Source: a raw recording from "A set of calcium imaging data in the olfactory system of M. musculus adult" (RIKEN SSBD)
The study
The authors use in vivo two-photon GCaMP imaging at several levels of the adult mouse olfactory system (sensory neuron cell bodies, their axon terminals in glomeruli, and mitral/tufted cells) to compare activity during nasal airflow and during odors.

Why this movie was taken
It is one of a series of repeated trials at different airflow rates (files at 50, 100, 200 and 300, probably mL/min), collected to compare activity across rates and trials. This is trial 4 at rate 100, field anterior1, showing mitral/tufted cell dendrites in olfactory bulb glomeruli. The GCaMP variant is not recorded. Both panels show the same 509 x 509 µm field (1.99 µm per pixel). Left: fluorescence in gray, fixed contrast. Right: dF/F against the mean of 0-9 s; black no change, red +30%, yellow +80%, white +150% or more, blue -25%, cyan -50%. There are 104 frames, 0.429 s apart, from 0.0 to 44.2 s of a 45 s recording. Airflow times are not recorded; onset near 13 s is only inferred from sampled trials, and the end is unknown. Frames are a 3-frame running mean, without motion or bleaching correction. Single sniffs cannot be resolved; fast flicker or banding may be aliasing.

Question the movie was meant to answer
Does fluorescence in the glomeruli change during nasal airflow at this rate and, if so, where, when and in which direction?

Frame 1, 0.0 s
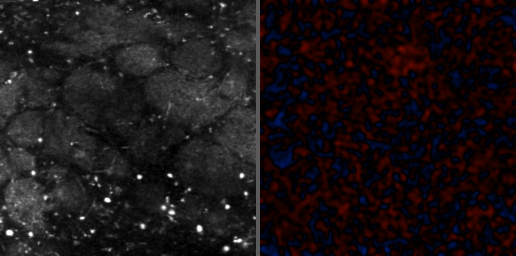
Each rounded territory here is a glomerulus, where axons of olfactory sensory neurons expressing one receptor type converge on the apical dendritic tufts of mitral and tufted cells. GCaMP is in those tufts, so fluorescence follows their calcium, which rises when sensory glutamate depolarizes them and their spikes spread back into the dendrites. Periglomerular and short-axon cells, unlabelled here, can inhibit both the sensory terminals and the tufts, so calcium can also fall below its resting level. In other work, many sensory neurons respond to mechanical force as well as odor, so airflow alone may drive some glomeruli and, through inhibition, suppress others. This trial tests that at rate 100.

The tufts are now in their resting, pre-stimulus state, presumably with the mouse's own breathing supplying a low background drive. Tufts fill the glomeruli with diffuse signal, separated by dim rims probably occupied by juxtaglomerular cells, and resting brightness differs between glomeruli, reflecting expression, focal depth or tonic calcium. The dF/F is mostly fine-grained noise. Only the small, brighter oval glomerulus and its edge sit slightly above their 0-9 s mean, while a few small glomeruli at the opposite side of the field sit slightly below, probably spontaneous fluctuation. The scattered bright puncta may be autofluorescent granules or labelled processes; one frame cannot tell.

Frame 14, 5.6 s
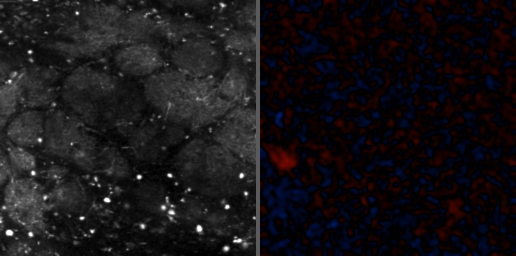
The mitral/tufted network is still at rest, but one small glomerulus near the field edge, just above the brightest large one, is spontaneously active. Its tuft calcium lies about 8% below its own mean in the first second or so, rises about 10% above it at 2.6 s, falls below again at 3.9 s, and is up by about 11% from 4.7 s to now. These percentages understate the true changes, because detector offset was not subtracted. The change fills the glomerulus and stops near its border, so its tufts probably share a fluctuating drive, such as breathing-linked sensory input or synchronized bursting among sister cells coupled within the glomerulus. Because breathing is undersampled, the apparent swings over seconds could be aliased sniff responses.

Most other glomeruli stay near baseline, and the oval glomerulus has lost its initial slight elevation, supporting spontaneous fluctuation there. The brightest large neighbour is now faintly low, too weak to establish lateral inhibition. A later airflow effect in the small glomerulus must exceed or outlast these swings.

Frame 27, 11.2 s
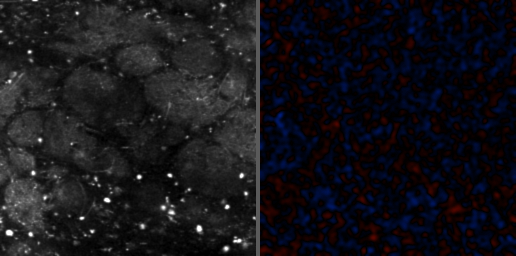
The mitral/tufted network remains at rest, and the spontaneous burst in the small glomerulus has ended. Its tuft calcium drops from about 11% above its mean to about 5% below by 6.4 s, recovers only to about 3% above at 7.7 s, then stays a little below through 11.2 s. A fall within about a second fits the shared drive stopping and calcium being cleared from the tufts. Because the 0-9 s mean includes its bursts, the slight deficit probably marks its quiet state, so it needn't mean active inhibition. The long pause favours irregular bursting over a steady breathing beat, though aliasing could still hide sniff responses.

The round glomerulus beside the oval one rises by about 5% at 9.9 s and returns to baseline by 10.7 s, so other tufts also fluctuate without airflow. The brightest large neighbour drifts from faintly low to about baseline, with no consistent opposition to the small glomerulus, which further weakens lateral inhibition. Thin changes along a nearby process and a glomerular rim probably reflect slight tissue movement. No glomerulus shows a sustained response, consistent with airflow not yet having begun.

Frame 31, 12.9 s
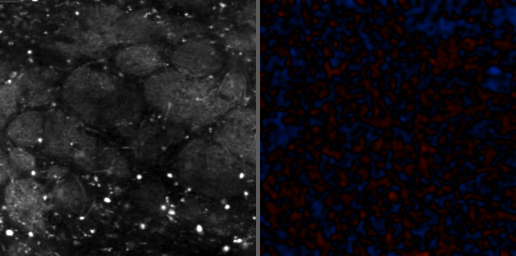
The network is still essentially at rest, with only small fluctuations as the inferred airflow onset near 13 s approaches. The previously bursting small glomerulus sinks about 6-8% below its mean at 12.0-12.4 s, no further than in the first second, and returns to baseline by 12.9 s. Its tufts probably passed through a lull in shared drive, although brief inhibition is possible. Its brightest large neighbour is faintly raised during the dip, too weakly to revive lateral inhibition.

At 12.9 s, a different small glomerulus, tucked against the large, process-rich one on the opposite side of the field, falls about 5% below baseline, and tissue beyond the round glomerulus near it is faintly low. That round glomerulus is faintly raised. This mixed pattern could be the first sign of airflow exciting some tufts and suppressing others, but it appears in only one frame and lies within the range of earlier spontaneous swings. It must persist or grow to count as a response.

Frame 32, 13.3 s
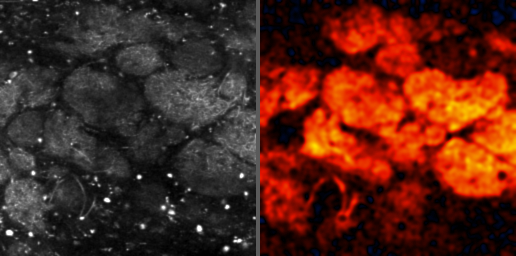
Mitral/tufted cells across most of the field have abruptly been excited, very probably by airflow starting; in other trials of this field the same burst begins at the same moment. Their tuft calcium rises about 20-50% within one frame step, and because the running mean still includes quieter frames, the true jump is probably larger. Sensory terminals probably release glutamate together, with external tufted cells and dendritic spikes amplifying it. Mechanosensitivity of sensory neurons, thought to contribute to airflow-locked activity without odor in other work [PMC7378796], could explain such breadth, though odor traces could contribute.

The response follows glomerular borders: the process-rich glomerulus, its neighbours and the cluster across the field rise most, while the rims stay dim, so tissue movement is an unlikely cause. The round glomerulus beside the process-rich one and another across the field barely change, probably lacking effective input or being held down by inhibition. The formerly bursting glomerulus rises about 20%, already beyond its largest spontaneous swing. Around one non-responding glomerulus, curved processes light up, probably dendrites passing to other glomeruli.

The mixed pattern at 12.9 s was not the start of this response: the dipping small glomerulus now rises, while the round one changes little.

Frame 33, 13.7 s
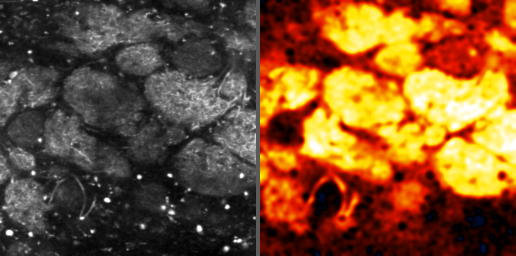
The mitral/tufted network is still climbing into its response: tuft calcium in most responding glomeruli roughly doubles its previous rise, to about 80-125% above baseline, with the process-rich glomerulus, its neighbours and the cluster across the field still leading. The running mean spreads an abrupt jump over several frames, so the two similar steps don't show recruitment is slow. Sustained terminal glutamate release and dendritic spiking probably drive it.

The formerly bursting small glomerulus now reaches about 65%, roughly six times its largest spontaneous swing. The round glomerulus beside the process-rich one reaches about 30%, weak drive or scattered light from its neighbours, while the one across the field stays within about 6% of baseline.

The glomerulus framed by the lit curved processes stays at baseline while its surroundings brighten. Its tufts probably receive no effective sensory drive, or excitation and inhibition cancel; the frame shows no drop that would demonstrate suppression. The processes brighten without it, supporting their belonging to other glomeruli.

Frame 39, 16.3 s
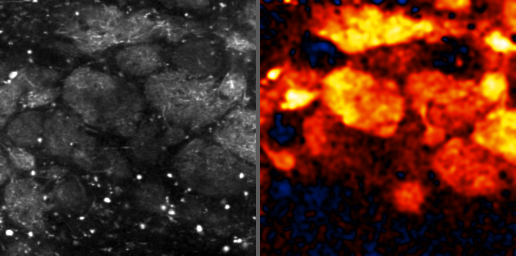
The mitral/tufted response peaks at about 14.2-14.6 s, with many glomeruli near or above 150%, then declines at different rates, so the broad onset burst gives way to a more selective response. The glomerulus above the oval one is still near 80%, the large central one holds about 50-75%, and a compact part of a glomerulus near the field edge stays brighter still, above 120%. The process-rich glomerulus drops to about 35%, the cluster below the central one to about 15-25%, and the brightest large glomerulus is back at baseline. Adapting sensory input and recruited inhibition could both cause this; in other work, fading of mitral/tufted responses during prolonged odor was traced to the periphery [PMC4585128]. Indicator clearance alone would not readily explain such unequal decay.

The formerly bursting glomerulus peaks slightly later, around 14.6-15.0 s, and outlasts its brightest neighbour.

The framed glomerulus lies only about 3% below baseline, no lower than it drifted before airflow, so suppression there is not established; its processes fade by about 15.9 s. A dim strip beside the glomerulus above the oval one is about 6% low, a clearer candidate for inhibition or lost background drive.

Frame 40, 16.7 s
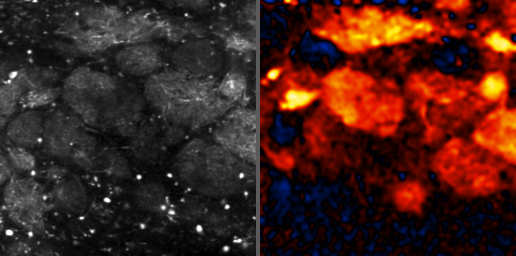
The mitral/tufted network is moving further from its onset burst into a sparser pattern, in which a few glomeruli stay active while others fade toward rest. Tuft calcium in the central glomerulus drops to roughly 35-45%, and the process-rich one sinks from about 35% to 25%. The small glomerulus tucked against the process-rich one still holds above 80%, and the compact territory at the field edge about 100%. Such different decay in touching neighbours points to glomerulus-specific drive, probably sensory channels that adapt at different rates, with local inhibition possibly sharpening the contrast.

The round glomerulus beside the process-rich one, which rose weakly at onset, has lost that rise and lies only about 1% below baseline on average, patchily and with one small spot still raised, so suppression is not yet shown. The dim strip beside the glomerulus above the oval one sinks to about 8% below baseline, within its own borders. Lost tonic input or local inhibition fits that better than a focus shift.

A thin curved process in the process-rich glomerulus outlasts the surrounding tufts, probably a single dendrite still active.

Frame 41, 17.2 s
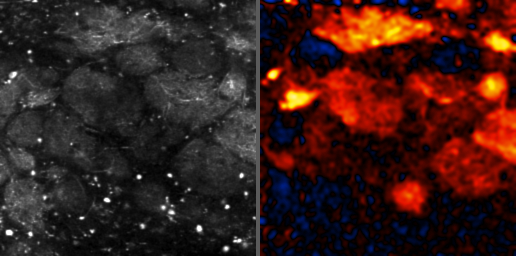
The mitral/tufted response keeps thinning out, with the large glomeruli losing drive while a handful of others hold theirs. Over this step, tuft calcium in the central glomerulus falls from about 40% to roughly 20-25%. The process-rich glomerulus and the large one below it also fade to about 17%, but the glomerulus above the oval one stays near 55-60% and the small one touching the process-rich one near 70%. A small, dim glomerulus set apart among the bright puncta holds or rises slightly, to about 35%. A global loss of signal, such as a focus shift, would not spare these, so the drive probably differs between receptor channels, with sustained sensory input in some and adaptation or inhibition in others.

The curved process in the process-rich glomerulus has now mostly faded, so its outlasting of the tufts was brief; two short stretches nearby stay raised near 40%, perhaps dendrites with stronger input. The round glomerulus beside it is still only about 1% below baseline, too little to separate suppression from resting fluctuation.

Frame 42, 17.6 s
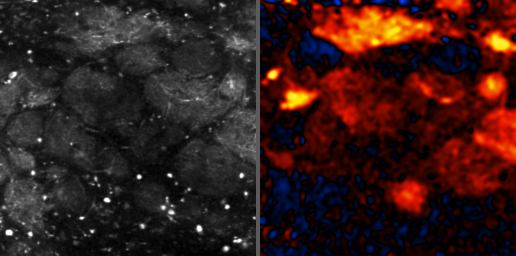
The central glomerulus keeps losing activity on both flanks. Tuft calcium falls from about 17% to 9% on its side facing the process-rich glomerulus and from about 28% to 18% on the opposite flank, so the two lose drive together while keeping an unequal level. Either tufts within this territory receive unequal drive, or it holds two adjoining glomeruli, which its brighter and dimmer resting halves would also fit. The large glomerulus below the process-rich one also fades, to about 13%, while the glomerulus above the oval one and the dim one among the puncta hold. The drive still differs between receptor channels.

In the process-rich glomerulus, the two raised stretches persist at about 35-40% and a faint arc now links them as the tufts around them quiet to about 10%. The arc runs along labelled fibres separate from the curved process that faded, and is probably a dendrite with stronger or slower-decaying calcium, though slight movement of a bright fibre could contribute. The round glomerulus beside it is about 2% below baseline, still within its resting fluctuation.

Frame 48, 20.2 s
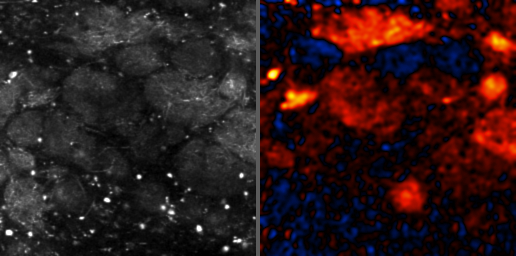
The mitral/tufted network combines a slow decline with a shared pulse of renewed drive near 19 s. Tuft calcium climbs from about 52% to 67% in the small glomerulus touching the process-rich one, from about 27% to 35% in the large edge one beyond it, and from about 17% to 25% on the central glomerulus's stronger flank, and falls back by 20.2 s. The same pulse appears within half a second in two of three other trials at this rate and about a second earlier in the third. It is therefore probably tied to the airflow, perhaps a rhythm in delivery seen through slow sampling, and not a chance sniff. The glomerulus above the oval fades to about 40%, and the dim one among the puncta barely changes, suggesting channel-specific adaptation.

The oval glomerulus slips from baseline at 18.0 s to about 6% below by 20.2 s, and the round one to about 4% below. These deficits are small but recur in the other trials. The dim strip on the other flank of the active glomerulus is about 10% low. The changes fill these territories, so bleaching or a general focus change fits poorly. Lateral inhibition is possible, but in other work mitral/tufted suppression nearly always matched reduced glutamate input [PMC8059884], which favours lost sensory drive.

In the process-rich glomerulus, one raised stretch fades to about 20% while the other persists.

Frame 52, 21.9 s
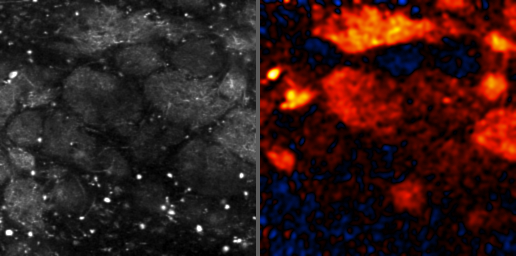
Several glomeruli are being driven again, in a second pulse about 3 s after the first. Tuft calcium in the central glomerulus's stronger flank climbs from about 15% at 20.6 s to nearly 30% by 21.9 s, while its flank facing the process-rich glomerulus gains less. The glomerulus above the oval one strengthens from about 40% to 50%, and the large one at the field edge beyond the process-rich one from about 16% to 30%. In other trials at this rate the central and edge glomeruli pulse again within about half a second of this one, so the drive is probably linked to the airflow, through a periodic component or its alias, and not to a spontaneous change of sniff.

The formerly bursting small glomerulus begins rising earlier, from about 13% at 20.2 s, and reaches about 33%, above its pre-airflow swings. Its size and timing differ from trial to trial, so its own bursting probably adds to the airflow drive. The dim one among the puncta weakens from about 27% to 20%, so a global brightness or focus change fits poorly.

The oval glomerulus stays about 4-5% low. The round one moves to within about 1-2% of baseline, a change no larger than its resting fluctuation, so it cannot tell whether an active neighbour inhibits it.

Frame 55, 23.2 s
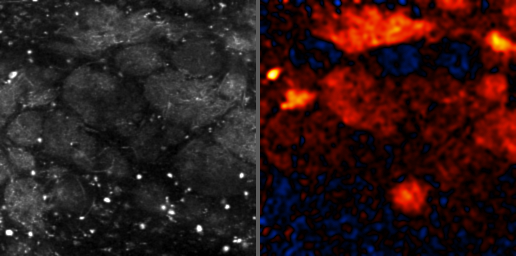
The renewed excitation is already fading, so it was a brief pulse on top of a slower response. The formerly bursting glomerulus falls from about 33% to 20% by 22.7 s and to about 9% by 23.2 s. The large edge glomerulus beyond the process-rich one and the small one touching the process-rich one weaken mainly after 22.3 s, to about 17% and 25%. The central glomerulus slips to about 10-20%. Because the pulse itself recurs at similar times in other trials, a drop in airflow-linked drive explains this shared decline better than a chance sniff, with clearance and inhibition shaping each decay.

The dim glomerulus among the puncta does the opposite, climbing from about 20% to 30% by 22.7 s and holding there. Its sensory channel may respond later, or its tufts may be released from inhibition; a single synchronous drive cannot explain both patterns. The compact edge territory stays high. The glomerulus above the small bursting one, which barely answered onset, begins to rise, reaching about 8%.

The oval glomerulus remains about 5% low and the round one about 3%.

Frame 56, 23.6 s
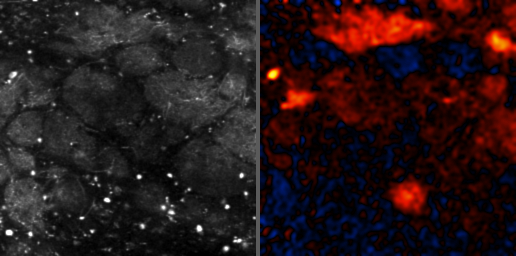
Mitral/tufted activity is still falling after the renewed pulse, and the decline is now shared more widely. Tuft calcium in the central glomerulus drops to roughly 5-10%, the large cluster below it slips to baseline, and the small glomerulus touching the process-rich one and the large edge one beyond it fall to about 16% and 10%. A compact patch of tufts beside the central glomerulus also weakens, from about 53% to 39%. A common loss of drive would fit, with residual calcium then being cleared. Other trials at this rate lose their activity within about half a second of this moment, so airflow may be ending; a chance pause in sniffing fits less well.

The strongest responders lag: the glomerulus above the oval one falls only to about 30%, and the dim one among the puncta to about 28%, so their sensory input may adapt less or their calcium clear more slowly. The glomerulus above the small bursting one holds its new rise of about 7%. One short stretch in the process-rich glomerulus stays raised as the tufts around it quiet. The oval and round glomeruli remain about 4-5% below baseline, consistent with continued suppression or lost tonic input.

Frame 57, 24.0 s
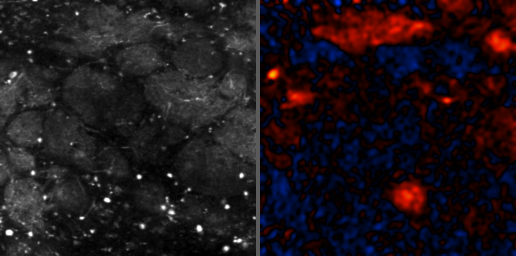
Mitral/tufted cells are losing drive across more of the network, and the strongest responders no longer escape it. Tuft calcium in the glomerulus above the oval one drops from about 30% to 18%, and the compact patch beside the central glomerulus and the compact edge territory weaken to about 25% and 35%. The central glomerulus is now near baseline, and the small one touching the process-rich glomerulus is at about 9%. The resistance I noted at 23.6 s was therefore mostly a delay, except in the dim glomerulus among the puncta, which holds about 25%. The same fall comes at nearly the same time in other trials at this rate, so airflow is probably ending, with residual calcium being cleared. A focus shift explains it poorly, since the already low oval glomerulus hardly deepens.

The dim strip bordering the strong glomerulus on its other flank sinks again, from about 4% to 7% below baseline. Local inhibition there is possible, though lost background drive fits equally well. In the process-rich glomerulus, one short stretch persists and a second patch stands out again as its surroundings quiet, probably dendrites with slower-decaying calcium.

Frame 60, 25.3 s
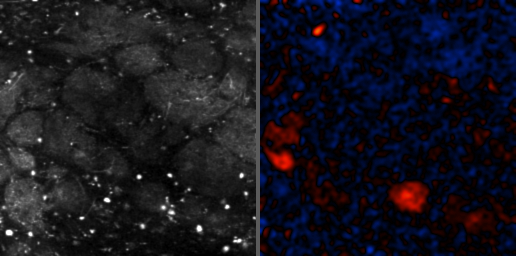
The airflow-driven excitation collapses across most mitral/tufted cells, very probably because airflow has ended: in every other trial at this rate it collapses within about half a second of this time. Tuft calcium in the glomerulus above the oval one falls from about 18% to baseline within one step, by 24.5 s; the compact edge territory and the patch beside the central glomerulus drop with it. Calcium clearance can account for this speed, since the brightest large glomerulus lost its onset rise as quickly, and no lateral jump of the tissue accompanies the fall.

Drive persists or rises elsewhere. The dim glomerulus among the puncta holds near 23%, and the formerly bursting one climbs from about 5% to 25% as its neighbour above reaches about 8%. Returning spontaneous bursts in the small one, and a delayed response to airflow or to its ending in the neighbour, could explain this.

The oval glomerulus moves from about 6% to 3% below baseline, while the round one sinks to about 7% below and the strip on the other flank of the collapsed glomerulus stays about 8% low. The deficits therefore do not all lift when that active glomerulus falls silent, which argues against it being their common source of inhibition. A small elongated spot at the edge of the collapsed glomerulus remains raised, perhaps a single dendrite.

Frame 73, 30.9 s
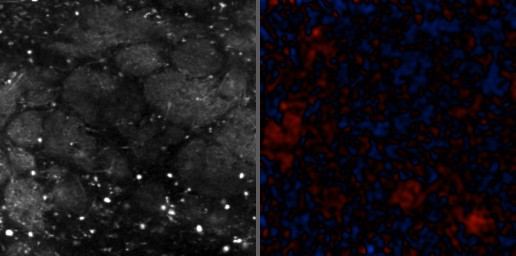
The mitral/tufted network settles near rest, with activity confined to a few glomeruli. Tufts across most of the field show no renewed strong response for over five seconds, which supports an end of airflow.

The formerly bursting glomerulus falls from about 25% to near baseline by 27.0-27.5 s, while its neighbour above climbs to about 24% at 27.5 s, then fades to about 7%. The neighbour's late rise appears in every other trial examined, peaking at 26-30 s, so it is probably a delayed response to airflow or its ending, such as slow sensory input or rebound, and not spontaneous. The dim glomerulus among the puncta drops to about 10% by 26.6 s and to about 7% by 30.9 s, whereas a dim territory beyond it fluctuates around 5-15%.

The oval glomerulus recovers by 26.2 s and the round one by about 29 s, consistent with lifted inhibition or returning tonic input. The small one touching the process-rich glomerulus instead lies about 10% below baseline from 27.0 to 29.6 s and has half recovered by 30.9 s, perhaps an undershoot after its long activity.

The elongated spot brightens to about 100% at 27.0-27.9 s, then mostly fades by 30.0 s. At roughly 20 by 12 µm, it could be a tufted cell body, though a short length of dendrite is also possible.

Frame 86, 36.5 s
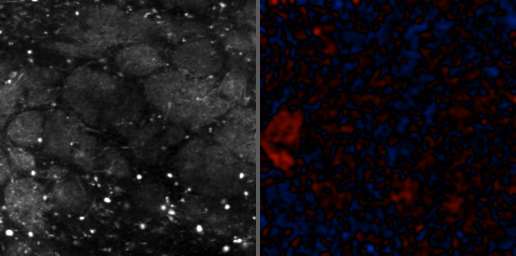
The mitral/tufted network stays near rest, and the small glomerulus has returned to irregular bursting like that before airflow. Its tuft calcium sinks about 10% below its mean at 32.6 s, jumps to about 18% above by 34.7 s, is near baseline at 35.6 s, and is up about 14% by 36.5 s. This probably reflects synchronized bursts in coupled sister tufts; in slices, mitral cells with an intact tuft burst spontaneously about every 3 s [PMC5776129]. Aliased sniff input remains possible.

Its neighbour above stays raised by about 10-14% throughout, so its drive is slower, the tail of its delayed post-airflow response. The small glomerulus dips as this neighbour is strongest, hinting at lateral inhibition, but both are active at 34.7 and 36.5 s, so any inhibition is not dominant.

The dim glomerulus among the puncta and the territory beyond it fade to about 5% or less. The dim strip that sank below baseline during airflow now rises to about 10-14% above it around 32.6-33.5 s. It does so late in other trials too, so a rebound or delayed drive of its tufts fits better than tissue movement. Fibres at the field edge darken slightly, which movement could explain.

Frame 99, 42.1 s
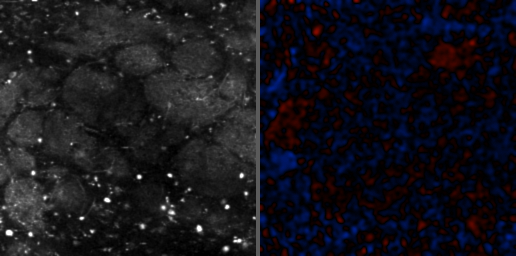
The mitral/tufted network stays near rest, while the small bursting glomerulus keeps cycling. Its tuft calcium peaks at about 22% at 36.9 s, falls to about baseline by 38.2 s, returns to roughly 16-18% at 39.5-39.9 s, then drops to about 9% below its mean by 42.1 s. This repeats its pre-airflow behaviour at roughly 2-3 s spacing, so intrinsic synchronized bursting fits better than a lingering airflow effect, though aliased breathing input remains possible.

Its neighbour above holds about 7-11% through 40.3 s, including while the small one is quiet, then fades to about 4%. Their separate timing supports different drives and further weakens lateral inhibition between them.

The round glomerulus that fell below baseline during airflow rises by about 5% at 39.0 s and again at 42.1 s, no more than its brief rise before airflow. Its tufts are probably receiving spontaneous or sniff-linked input; such a small, repeated flicker gives no evidence of rebound from suppression. The darkened edge fibres again suggest slight tissue movement.

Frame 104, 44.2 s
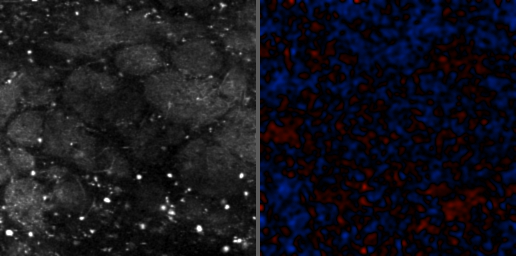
The mitral/tufted network ends the trial near rest, with faint, separately timed activity in a few glomeruli. The round glomerulus loses its 5% rise by 42.5-42.9 s, and only a patchy trace returns at 44.2 s, so its late activity was a short spontaneous or sniff-linked event.

The glomerulus above the small bursting one climbs again to about 9% by 42.9-43.3 s, then halves by 44.2 s. The fade I described at 42.1 s was therefore only a pause. The small one rises weakly alongside it, to about 5%, then returns to baseline; this overlap again argues against dominant inhibition between them. A patch in the dim territory beyond the glomerulus among the puncta builds from 43.3 s to about 7%, perhaps through its own fluctuating drive.

The faint, diffuse deficit of a few percent across the far tissue ignores glomerular borders, so bleaching or slight focus drift fits better than suppression. Nothing since the airflow resembles the broad burst at 13.3 s, supporting airflow as its likely cause, with small border-matched decreases in the oval and round glomeruli.

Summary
Sensory axons excite mitral and tufted cell tufts within each glomerulus, while local interneurons can restrain them. GCaMP here reports tuft calcium; percentages are lower bounds because detector offset was not subtracted. Until 12.9 s the network rested, apart from one small glomerulus that burst irregularly. At 13.3 s most glomeruli were excited almost together, and many reached about 150% or more by 14.2-14.6 s. The response then became selective. By 16-20 s many tufts had returned toward rest, while the glomerulus above the oval one, the dim one among the puncta and a few compact territories stayed active. The oval and round glomeruli fell about 3-6% below baseline after their onset rises, and a dim strip about 10%. This divergence probably reflects channel-specific sensory adaptation, with lost sensory input or inhibition in some. Two brief pulses near 19 and 22 s recur at similar times in other trials, so they are probably airflow-linked. Most excitation collapsed between 23.6 and 24.5 s, as in the other trials at this rate, very probably as airflow ended. The glomerulus above the bursting one then peaked late, at 27.5 s. The suppressed glomeruli recovered by about 29 s, and weak irregular activity continued until 44.2 s.

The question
Largely answered. Glomerular fluorescence clearly changes. It rises across most of the field at 13.3-13.7 s, strongest in the process-rich glomerulus, its neighbours and the cluster across the field, while the process-framed glomerulus stays at baseline. By 20.2 s increases persist in several glomeruli, and the oval and round ones and the dim strip are slightly below baseline within their borders. At 24.0 s increases are fewer, and at 44.2 s the field is near rest. Airflow is the likely cause because onset comes at the same frame in all six trials compared and the collapse within about half a second in all four at this rate. Its times are still unrecorded, and odor traces are not excluded. Single trials at 50 and 300 have a similar onset burst, but the sustained phase in the glomerulus above the oval one was about 5% at 50, 43% here and 117% at 300, suggesting that rate mainly sets the later response.

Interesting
1. The oval glomerulus reverses sign, about 75% up at 13.7 s and about 6% below baseline by 20.2 s. Similar small deficits occur in the other trials at this rate but not in the one at 300, where it stays excited. Delayed inhibition or lost tonic input could explain it; elsewhere, mitral/tufted suppression usually matched reduced glutamate input [PMC8059884]. I am fairly sure of the reversal, not of its cause. Imaging sensory terminals and tufts together, then blocking GABA receptors, would separate these.

2. Touching glomeruli decay very differently: the small one against the process-rich one is still above 80% at 16.7 s while its neighbour is near 25%. Receptor channels may differ in mechanical sensitivity or adaptation. I am confident of the difference. Repeated trials across rates with receptor-identified glomeruli, plus imaging of their sensory terminals, would test this.

3. The small glomerulus bursts by about 10-20% before and after airflow, with no consistent timing between trials, while its touching neighbour responds late, peaking after the collapse in every trial compared. This suggests intrinsic sister-cell bursting in one and a delayed or rebound response in the other. I am confident of the late response, moderately so of intrinsic bursting because breathing is undersampled. Faster imaging with recorded respiration, varied airflow duration, and naris occlusion would distinguish these.

